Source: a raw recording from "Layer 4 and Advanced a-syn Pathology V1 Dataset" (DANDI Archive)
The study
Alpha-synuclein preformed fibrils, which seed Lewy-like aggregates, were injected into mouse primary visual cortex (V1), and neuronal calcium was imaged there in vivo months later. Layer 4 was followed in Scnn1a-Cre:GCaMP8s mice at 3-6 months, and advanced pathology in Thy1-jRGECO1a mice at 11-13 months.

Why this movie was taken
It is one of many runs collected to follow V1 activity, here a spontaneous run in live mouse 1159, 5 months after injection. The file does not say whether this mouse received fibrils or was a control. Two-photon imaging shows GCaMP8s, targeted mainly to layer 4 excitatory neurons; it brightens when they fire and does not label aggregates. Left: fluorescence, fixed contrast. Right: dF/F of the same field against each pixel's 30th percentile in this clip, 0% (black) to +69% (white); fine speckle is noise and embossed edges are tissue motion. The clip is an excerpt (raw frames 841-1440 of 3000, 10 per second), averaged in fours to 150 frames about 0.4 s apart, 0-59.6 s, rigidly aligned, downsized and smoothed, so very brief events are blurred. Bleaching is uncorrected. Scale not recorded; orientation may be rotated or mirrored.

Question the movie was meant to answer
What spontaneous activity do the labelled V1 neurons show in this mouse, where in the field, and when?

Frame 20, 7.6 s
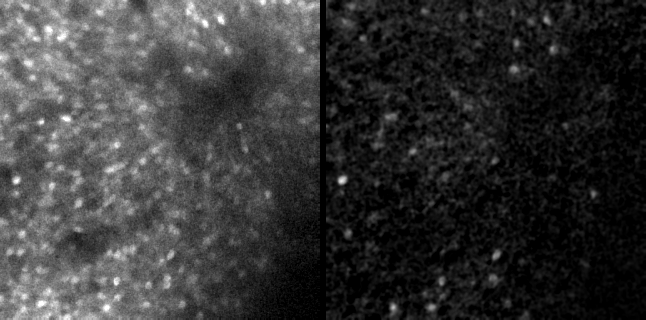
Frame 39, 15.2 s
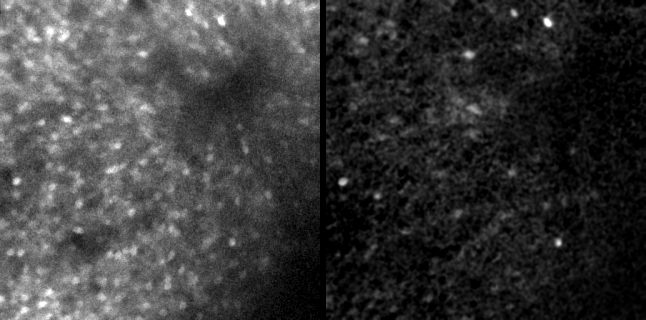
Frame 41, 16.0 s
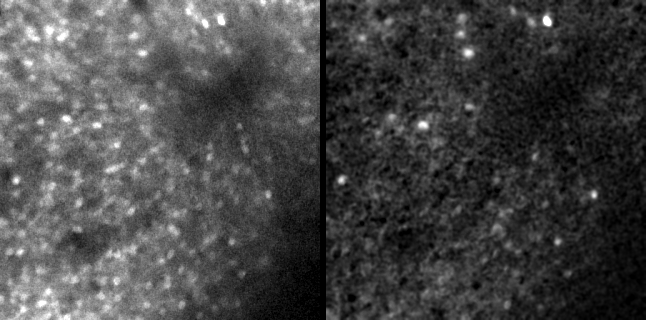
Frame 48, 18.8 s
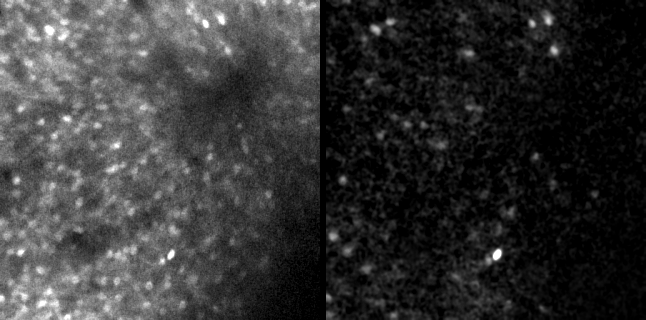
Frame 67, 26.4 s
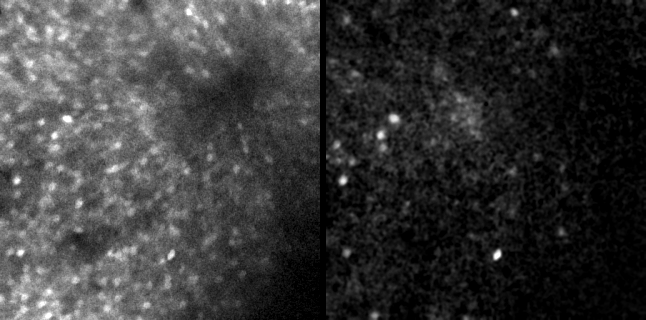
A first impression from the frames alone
One layer 4 neuron stays above baseline for about half a minute, then goes silent for the rest of the clip. The notes describe this cell as separate episodes. In the contact sheets a compact soma at the same place is raised in essentially every sampled frame from 6.8 to 40.8 s, weak at 15.2-20.4 s and intense at 11.6-13.6, 22-26 and 28.8-30.4 s. It is absent at 42.4 s and is not clearly seen again. Most other cells have turns of a few seconds. GCaMP8s decays far faster than this, so near-continuous spiking with modulated rate is the simplest inference. A long up-state, a hub-like or hyperexcitable cell, or impaired calcium clearance would also fit. The abrupt end makes it more unusual than a generally bright cell.

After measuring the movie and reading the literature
A neuron's half-minute bout is real, unexplained
One nerve cell in a mouse's visual cortex stayed bright, with repeated rises and falls, for about 36 seconds and then faded over a few seconds; the bout is real, but one short excerpt cannot show whether a shared brain state, something special about this cell, or partly a slow shift of focus set its start and end.

Tests that matter most could not be run: there is no running, pupil, axial-position or treatment record, and only 60 of 300 s were available. One decisive check that could be run came out ambiguous and is given below.

What is seen is solid. One soma of 237 ROIs stays above 0.2 dF/F from 6.4 to 41.6 s, the longest bout and highest mean in the clip. Its bout-to-late change is 0.66, against 0.008 (SD 0.039) in 155 inactive ROIs. The ring is flat and the centroid is fixed. The bout is made of several rises, with falls within seconds and a final decline of about 2 s time constant, so it is neither a plateau nor failed clearance; other cells' largest events half-decay in 1.2-4.0 s, n=43. The ending is a decline over about 4 s, and small bumps persist to 46 s, so 'abrupt' and 'silent' overstate it. Repeated spiking is inferred.

Why it starts and stops is untested. Its slow envelope resembles that of distant active cells: 18 of 63 correlate above 0.5, and the first mode of 71 far cells correlates 0.88, above all 121 shifts. However, that mode barely exceeds its own null (25.2% against 22.8%). The same time course, sign-reversed, runs through inactive ROIs (r=-0.93), and removing inactive modes leaves a coupling of 0.03. Within 0-40 s the coupling (0.48) is not beyond chance. The sharing therefore rests mainly on the change near 42 s and could be a network state or a slow focal drift. Drift alone does not readily give a twofold change in one soma with its neighbour unaffected.

Processing could matter in four ways. Four-frame averaging and smoothing merge brief events and may make the bout look more continuous; the fixed contrast clips peaks in about a third of frames; the excerpt hides recurrence; the single plane hides axial shift. None of these would create a 36 s elevation confined to one soma, but sub-peaks and onset times are uncertain. My analysis worked from the left panel, not from the right panel's baseline choice.

Elsewhere, bouts of at least 20 s occur in 4 of 5 other movies, and one of 35.6 s in mouse 1160. In the same field during gratings this cell stays below about 0.31. Across six movies long bouts and population coupling are weakly related.

The nearest opened paper, PMC6458908, already describes single neurons changing rate over tens of seconds; only a layer 4 calcium example remains new. Fibril-related hyperactivity is known in PMC8643497, but cannot be argued for this mouse. Running, pupil and the full run would decide.

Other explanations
1. Slow axial drift shaping the shared envelope (about 0.3) or producing most of A's bout (about 0.08). For: the mode shared by active cells also runs through inactive ROIs (r=-0.93), loadings have both signs (23 above 0.5, 10 below -0.5), and the focus index is 0.82 (circular). Against as the whole cause: inactive ROIs change by 0.08 or less at the 95th percentile while A changes by 0.66; A repeatedly rises and falls within seconds; the neighbour 14 px below does not follow. The inactive mode may itself be weak neural activity or over-subtraction of the shared regressor; untested.
2. Cell-specific intense firing, hyperexcitable or otherwise (about 0.2). For: A is the extreme of 237 ROIs; long bouts and population coupling are only weakly related (rank r 0.15-0.41 in 6 movies); in this clip three of the five longest-bout cells do not follow the far mode. Against a fixed abnormality: A has no long bout in the gratings run. Fibril-caused: about 0.05, untestable without treatment labels.
3. Failed calcium clearance (0.02): fast falls and tau about 2 s argue against.
4. Overlapping cells (0.03): one centroid, core-rim r=0.98; axial overlap not excluded.
5. Hub or driver (0.02): correlation with its closest partner peaks at zero lag, 0.4 s resolution.

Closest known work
Nearest: PMC6458908 (opened, passages): single neurons in mouse frontal cortex change firing over tens of seconds, coupled positively or negatively to slow population rate and to pupil; it notes V1 cells of both signs in earlier work. Same: tens-of-seconds changes. Differs: electrophysiology, frontal cortex, arousal measured. Left as new: only this one example in layer 4 calcium data.
PMC5030095 (opened, passages): locomotion modulates excitatory cells in V1 layers 2/3 and 4. Differs: running recorded; no such single-cell bout in the passages read.
PMC8643497 (opened, passages): after striatal fibrils, layer 2/3 somatosensory cells have more frequent, larger transients with unchanged kinetics. Differs: region, layer, sensor, controls; no such bout in the passages read.
PMC10060165 (opened, passages): jGCaMP8 signals rise and decay rapidly in V1, so a single 36 s transient is unlikely. Differs: indicator paper.
PMC8376248 (not opened; abstract): spontaneous V1 ensembles, stable and transient.

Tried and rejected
- Focus index from high- and low-phase templates: r=0.82 with A, circular; replaced by inactive-soma contrast and inactive-ROI modes. The second of these went against my first reading that sharing was clearly neural, so that claim was lowered.
- Long bouts generally reflect the shared mode: not supported; 2 of 5 other movies' longest-bout cells pass.
- Single slow transient: rejected.
- Uniqueness beyond this clip: rejected; two cells in mouse 1160 reach 32.8 and 36.0 s at 25% of their own peak.
- Near-duplicate trace at (11,189) as a scan ghost: difference correlation only 0.28; that ROI is clipped in 63 frames.
- The other run of mouse 1159 (16238999) did not register to this field, so A could not be followed there.
- Treatment comparison and full 3000-frame trace: not possible here.

